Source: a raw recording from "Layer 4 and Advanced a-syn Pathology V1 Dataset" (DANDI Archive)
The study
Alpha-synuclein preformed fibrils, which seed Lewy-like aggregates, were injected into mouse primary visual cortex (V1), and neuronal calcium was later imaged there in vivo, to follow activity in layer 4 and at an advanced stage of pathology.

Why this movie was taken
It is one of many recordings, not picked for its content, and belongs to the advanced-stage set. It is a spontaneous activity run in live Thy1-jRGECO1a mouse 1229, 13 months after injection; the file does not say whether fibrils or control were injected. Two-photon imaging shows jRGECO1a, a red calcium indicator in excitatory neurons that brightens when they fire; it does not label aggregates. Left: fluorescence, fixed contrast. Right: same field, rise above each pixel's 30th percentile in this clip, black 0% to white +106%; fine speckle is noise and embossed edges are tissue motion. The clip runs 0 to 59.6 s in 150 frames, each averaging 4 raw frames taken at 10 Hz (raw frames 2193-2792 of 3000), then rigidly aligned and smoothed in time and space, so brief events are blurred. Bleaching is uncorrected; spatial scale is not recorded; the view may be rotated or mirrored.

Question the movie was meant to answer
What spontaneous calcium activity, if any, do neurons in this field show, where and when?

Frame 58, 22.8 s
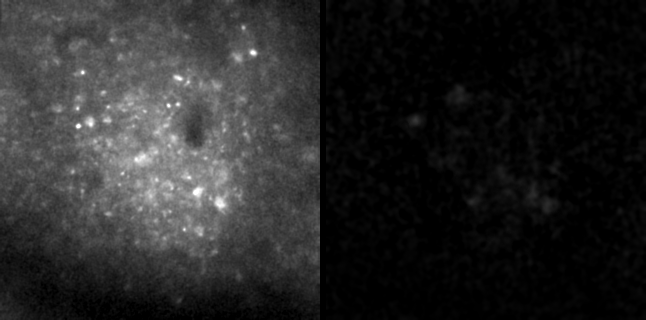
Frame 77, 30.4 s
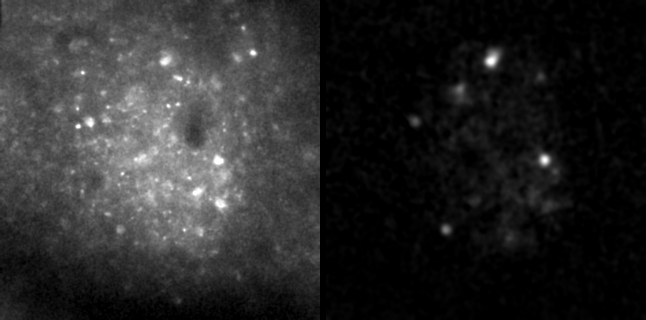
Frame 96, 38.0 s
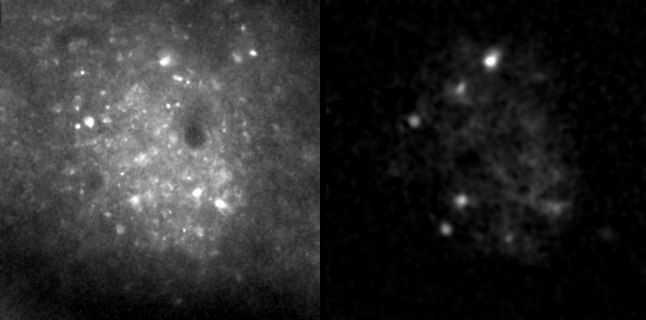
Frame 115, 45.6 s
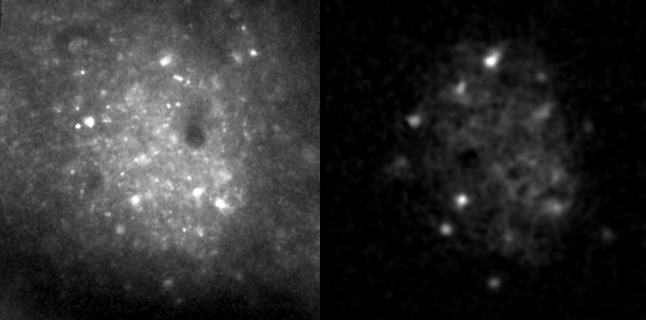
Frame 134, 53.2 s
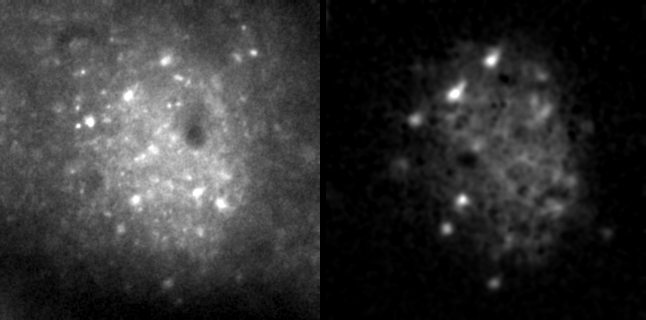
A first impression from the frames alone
A slow neuropil rise fills an oval matching the bright central field and stops at its margin. Seen: from about 20 s the rise map fills a central oval that brightens to the end, while the surrounding tissue stays almost flat. The oval coincides with the brightest resting tissue. It lags the first cells by more than ten seconds. Inference: a local circuit with spreading recruitment could do this. So could laser-induced stress, which rises steeply with intensity and would follow a vignetted illumination profile. Unsubtracted background would also shrink relative rises at the dim edges.

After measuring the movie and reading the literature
A confined oval of cortex slowly brightens
In one recording, an oval patch of mouse visual cortex grew about 40 percent brighter over 50 seconds while the tissue around it did not, and 23 of 24 detected cell-like spots that lit up were still bright at the end; the cause is untested, with stress from the imaging laser one leading possibility and runaway activity in the tissue the other.

First, what cannot be tested here: laser power, the illumination profile, a shifted field and the rest of the recording are unavailable, so the cause is open.

What is seen is firm. In this mouse's visual cortex an oval of tissue brightens for about 50 s while its surround fades slightly. With cell sites masked, 68 of 68 neuropil tiles inside rise more than 10%; none of 206 outside does, and the margin is graded, with 44 of 87. The idea that dim edges hide an equal fractional rise fails: at equal resting brightness the signal climbs 138 units inside and falls 8.5 outside.

The cells are unusual too. A detector that does not demand late brightness finds 24 spots, and 23 are still raised at the end. The same detector finds 18 in five other movies, of which 2 are sustained. About half rise within six seconds; the others climb slowly.

Two points of the first reading change. The neuropil starts at about 11 s, after two of six measured cells but before the other four. And the oval only partly matches the brightest tissue: equally bright tissue to the upper left stays flat.

Does the rise spread? The fitted footprint stays nearly constant as amplitude grows more than tenfold, though early fits are poor. Outer tiles start later (rho 0.42), as do those farther from the first cell (0.28), but simulated slow fronts from that cell would give 0.88-0.99, and the trends shrink to about 0.15 once amplitude is allowed for. A slow radial front is unlikely; fast or irregular recruitment is not excluded.

Processing is an unlikely source. Averaging four frames and smoothing blur brief events but cannot make a 50 s regional rise, and the left panel, which has no baseline division, shows it. The excerpt is 600 of 3000 raw frames, so earlier and later behaviour, including recovery, is hidden. Focus drift may contribute, since puncta fade and fine structure decorrelates.

I favour sustained calcium loading from local tissue stress, the imaging laser being the likeliest driver, at about 45%; intrinsic local excitation stays at about 28%. For the laser: central, sharp tissue, accelerating growth and no decay. Against it: the flat bright upper left, the spots outside the oval, and five runs without it. Injection status is unknown, so nothing here concerns synuclein.

No source paper was found. The nearest pattern, hippocampal microwaves, travels; photodamage fluorescence lacks cells switching on. This is one event in one mouse, mainly a warning to treat this run with care.

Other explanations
1. Intrinsic confined excitation (focal seizure-like or pathology-related), about 28%. For: matched-brightness difference, cells recruited one by one, weak later start with radius and with distance from the first cell. Against: no clear front. Synthetic fronts at 3, 6 and 12 px/s from the first cell, in this movie's noise, give rho 0.99, 0.97 and 0.88; the data give 0.28. Faster or non-radial spread is not excluded. No decay in the clip; absent in the other runs. Injection status unknown.
2. Local metabolic failure, depolarisation or injury around the vessel, about 12%. For: sustained elevation. Against: lumen half-area 429-517 px, slightly lower on average later but without a steady constriction; no travelling wave. The lumen brightens in proportion to its surround, so part of the signal is scattered or out-of-focus light.
3. Non-calcium fluorescence from photodamage (PMC4208781), about 8%. For: slow and accelerating. Against: 10 of 18 sustained sites rise within 6 s and one spot recovers.
4. Slow focus drift, about 5%. For: fine-structure correlation with the start falls to 0.77 in the oval, 0.88 left, 0.95 right; puncta fade 17% even outside and widen slightly. Against: lateral stability, fast-rising cells, confinement.
5. Gain or power increase, or unsubtracted background, about 2%. Outer field and puncta excess fall; matched-baseline absolute changes differ.

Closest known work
Nearest opened: PMC11265795 for the pattern, PMC4208781 for the favoured cause. Left as new: a confined, sustained rise in neocortical neuropil of a transgenic red-indicator mouse with a near-constant footprint, in one clip.
- PMC11265795 (passages read): confined (200-300 um) plateau-like calcium microwaves in hippocampus. Differs: they travel, follow viral expression, and were not seen in V1.
- PMC4208781 (passages read): cumulative multiphoton irradiation raises fluorescence, rate about the 3.2 power of laser power; cites basal rises in neurons with fluorescent dyes. Differs: label-free, no separate cells switching on.
- PMC9274136 (passages read): review of infrared heating, nonlinear phototoxicity and astrocytic calcium at 10 mW. Mechanism only.
- PMC11782206 (passages read): calcium wave after injury, some cells elevated tens of seconds longer. Differs: spreads, then depression.
- PMC8504421 (passages read): spreading depolarisations in rat focal ischaemia. Differs: expanding waves, no calcium map.
- PMC8643497 (passages read): cortical imaging in an alpha-synuclein model; no such rise in the passages read.
- PMC6181368 (passages read): Thy1-jRGECO1a line, lysosomal accumulation, 50-140 mW at 1100 nm; no such rise in the passages read.
- PMC8105372 (abstract only): pulsed infrared stimulation evokes cortical calcium with a separate beam.

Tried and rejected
- Offset or background: rejected by matched-baseline change and offset sweep.
- Slow radial front (3-12 px/s) from the first cell: disfavoured by synthetic fronts. My earlier wording 'nothing spreads' was too strong: a weak outward lag exists and shrinks with amplitude control.
- Plane-wave spread: R2 0.05, permutation p 0.053; not established.
- First cell list selected for late brightness, which biases towards sustained cells; replaced by an unbiased detector with other movies as control.
- Vessel constriction: no steady trend.
- Puncta fading as a local intensity probe: confounded; used only against a gain increase.
- Fixed optical vignette: bright areas differ between movies.

